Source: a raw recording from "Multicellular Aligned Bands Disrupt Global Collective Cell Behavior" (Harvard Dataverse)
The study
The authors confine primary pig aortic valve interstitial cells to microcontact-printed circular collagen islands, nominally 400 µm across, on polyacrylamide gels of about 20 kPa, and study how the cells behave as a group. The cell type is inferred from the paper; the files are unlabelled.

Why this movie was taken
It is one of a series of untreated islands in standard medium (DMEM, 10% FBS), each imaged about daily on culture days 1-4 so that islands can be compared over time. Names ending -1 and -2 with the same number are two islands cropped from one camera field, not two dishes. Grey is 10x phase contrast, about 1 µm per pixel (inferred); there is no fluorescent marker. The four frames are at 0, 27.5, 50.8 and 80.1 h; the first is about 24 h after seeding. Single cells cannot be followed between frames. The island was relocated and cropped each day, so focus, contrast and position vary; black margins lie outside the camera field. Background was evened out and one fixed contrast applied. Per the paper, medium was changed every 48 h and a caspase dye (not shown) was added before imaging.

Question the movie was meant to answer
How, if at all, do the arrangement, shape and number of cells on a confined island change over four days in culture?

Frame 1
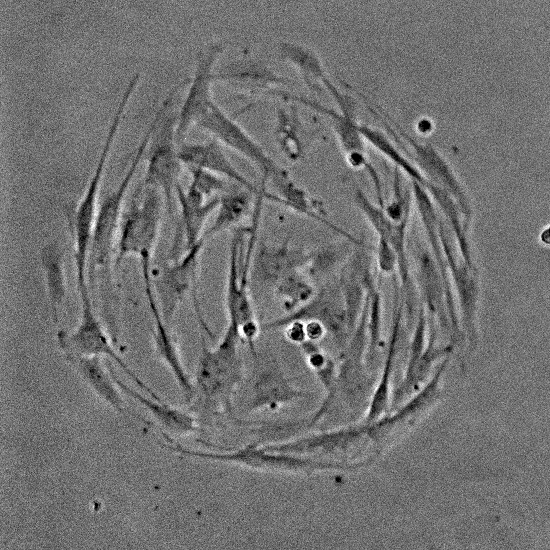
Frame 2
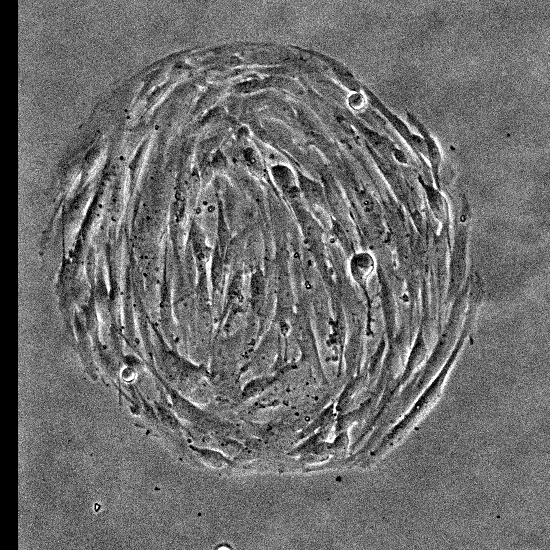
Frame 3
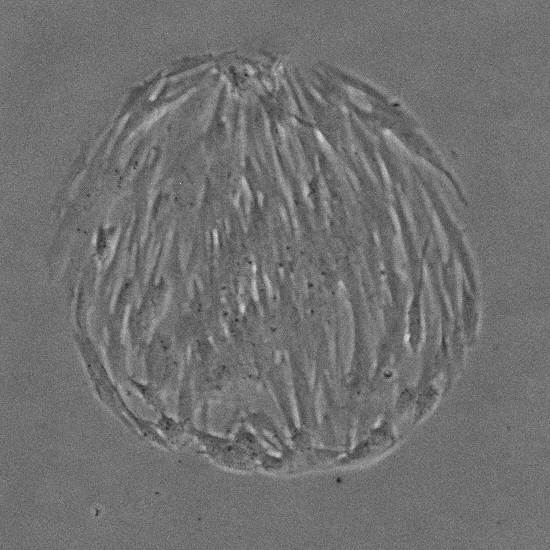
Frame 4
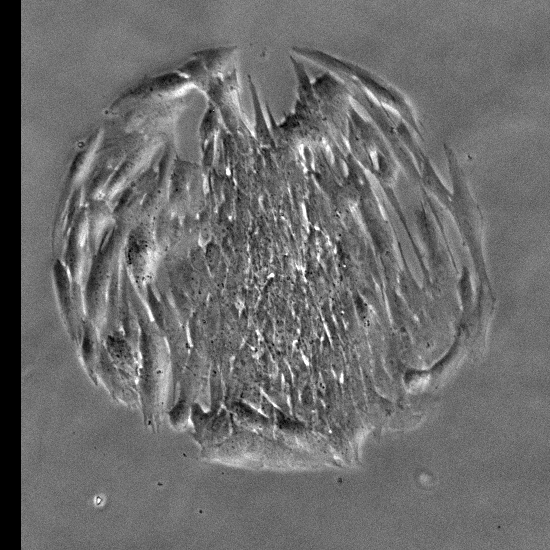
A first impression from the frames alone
Rim-parallel cells and a flat sheet persist at the pole that stays attached. Seen: this rim has a dense rim-parallel band at 0 h, a flattened edge with a thin bright margin at 27 h, broad dark cells along the rim at 53 h, and one broad sheet still reaching the boundary at 80 h. The sheet spans about the same stretch, roughly 150 µm, as the flattened edge at 27 h. The other pole has cells meeting the edge end-on and opens as a deep notch. Inference: cells lying across the axis may act as an anchoring strap that spreads axial load, whereas end-on convergence concentrates it. Whether the same cells persist cannot be known from daily frames.

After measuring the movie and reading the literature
One island pole keeps a thin attached sheet
On one small round patch of heart-valve cells, one end tore open while the other still reached the edge as a thin pale sheet, but in four patches cells lying along the rim the day before did not reliably tell which end would be lost.

The deciding tests are missing: no frames between 53 and 80 h, no actin, adhesion or traction signal, and no ablation. What follows is therefore a description of one island, checked against three others.

The first reader saw one end of this valve-cell island tear open by 80 h while the other still met the collagen edge, and proposed that cells lying along the rim act as an anchoring strap. The asymmetry is real. The top is a notch; at the bottom a sheet about 160 px wide reaches the same row as the edge at 27 and 53 h. In the outer rim at 53 h the bottom is more rim-parallel than the top in 80 of 80 analysis settings, with a method that separates synthetic rings from spokes.

Three things limit the description. At 27 h there is no such excess (11 of 80 settings). At 53 h the strap is thin: deeper in, both poles are end-on (-0.51, -0.45). And the attached pole is not intact. The edge moved inward beside the sheet, and the outermost dark cells withdrew from row 461 to 428, although that row also varied by 13-15 px earlier and a texture front showed no withdrawal. The sheet is pale where the rim was dark to neutral. Within the 80 h frame the four brightest of 24 rim sectors all lie there, so whole-frame contrast is not the cause; local focus or halo may add to it. It looks like a thin remnant or lamella.

The strap is not established. The less rim-parallel pole clearly lost more in two of four islands (main, 13-2) and within error in 29-2. In 28-2, the widest contrast (-0.07 against 0.78), neither pole was lost. The 29-2 bottom pole failed despite a rim-parallel band at 0 h. Whole-pole scores gave rho +0.25, p 0.38, n 14, non-independent, while six of seven within-pole sector correlations had the predicted sign using a weaker mask and overlapping sectors. The evidence is mixed.

Five of eight poles, in three of four islands, lost more than any flank. I infer that axial contraction loads both ends and that a thin part stays or re-spreads; this pole and both 28-2 poles, unlost by that measure, count against it. A 28-2 gap is re-covered by 80 h, whereas a pale sheet in 13-2 becomes a notch.

The source paper could not be opened. Nearest is PMC8478414: rim cells turning radial and islands retracting on soft substrates. What is left as new is one pole's sheet.

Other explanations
Rivals overlap; probabilities do not add to one.
A. Rim-parallel strap spreads axial load (first reader), 0.2. For: robust sign in the main movie at 53 h (80 of 80 settings); 13-2 53->80 h (S 0.23 vs 0.42, loss 0.47 vs 0.09); 29-2 within error (0.45+/-0.07 vs 0.54+/-0.13, loss 0.55 vs 0.31). Against: no outer-rim difference in the main movie at 27 h; 28-2 has the widest contrast (-0.07 vs 0.78) with no loss at either (0.01, 0.03); 13-2 27->53 h equal S (0.55, 0.53) with unequal loss (0.16, 0.30); the 29-2 bottom pole has a dense rim-parallel band at 0 h yet loses 0.31; 14 pole-days give rho +0.25, p 0.38, opposite sign to the prediction and weakened by non-independence and bad 28-2 masks.
B. New spreading over vacated collagen, 0.35. For: pale lamella-like look; a 28-2 rim gap at 53 h is largely re-covered at 80 h by eye. Against: outer limit unchanged, and no intermediate frames.
C. Rim failure already under way turns cells end-on, 0.3. For: top rim tangential at 27 h, ragged with a small gap at 53 h. Against: daily frames cannot order it.
D. Chance or uneven collagen/adhesion, 0.3: four islands, one asymmetric main failure.
E. Imaging artefact: under 0.05 for notch and sheet; about 0.15 for sheet brightness after the same-frame control.

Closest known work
Nearest opened: PMC8478414 (Xie et al., eLife 2021; selected passages). Same: fibroblasts on printed circles (344 µm) are circumferential at 24 h and radial at the rim by 48 h, needing contractility and cell-cell adhesion; on soft substrates they retract, likened to active dewetting. Differs: mainly rigid substrate, radial around the rim; the passages read do not test rim-parallel cells as an anchor.
PMC13274700 (Adv Mater 2026; selected passages). Same: aligned fibroblast sheets peel from edges and contract most along the alignment axis. Differs: 3T3 on PDMS, edges cut, two ends not compared.
PMC11285874 (abstract only): aggregates on compliant micropatterns, not pole loss.
PMC10334361 (source): could not be opened.
Left as new: only the description of one pole keeping a thin pale sheet in one island; the strap idea remains an untested hypothesis.

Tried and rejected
Sector-wise S against next-day loss: negative in 13-2 and 29-2 at 27->53 h (rho -0.59, -0.55), main 0.05 and -0.07, 28-2 -0.39 and +0.21, 13-2 53->80 h -0.33 (p 0.12). Within pole halves: main 0.07, -0.24; 28-2 -0.73, -0.08; 13-2 -0.70, -0.27; 29-2 -0.50. So 6 of 7 within-pole values have the sign the strap predicts, 2 with p about 0.01, but sectors overlap, so p is overstated, and these use the first mask, which had noise holes. The whole-pole comparison does not support it. The second mask reads half of 28-2 at 27 h as empty (0.53, 0.43) and its 53 h values (0.16, 0.19) may be inflated; not used as evidence. Circles for some 80 h frames were set by eye. Both masks underrate shallow loss beside the sheet; edge rows were used. 29-2 at 80 h not scored (island gone). Debris as a traction gauge dropped. Island 9-2 not available. My first draft said that the 53 h pole difference disappears with a slightly different window; the sweep shows the sign is stable, so this was narrowed. The draft's statement that no other island shows such a sheet was withdrawn.

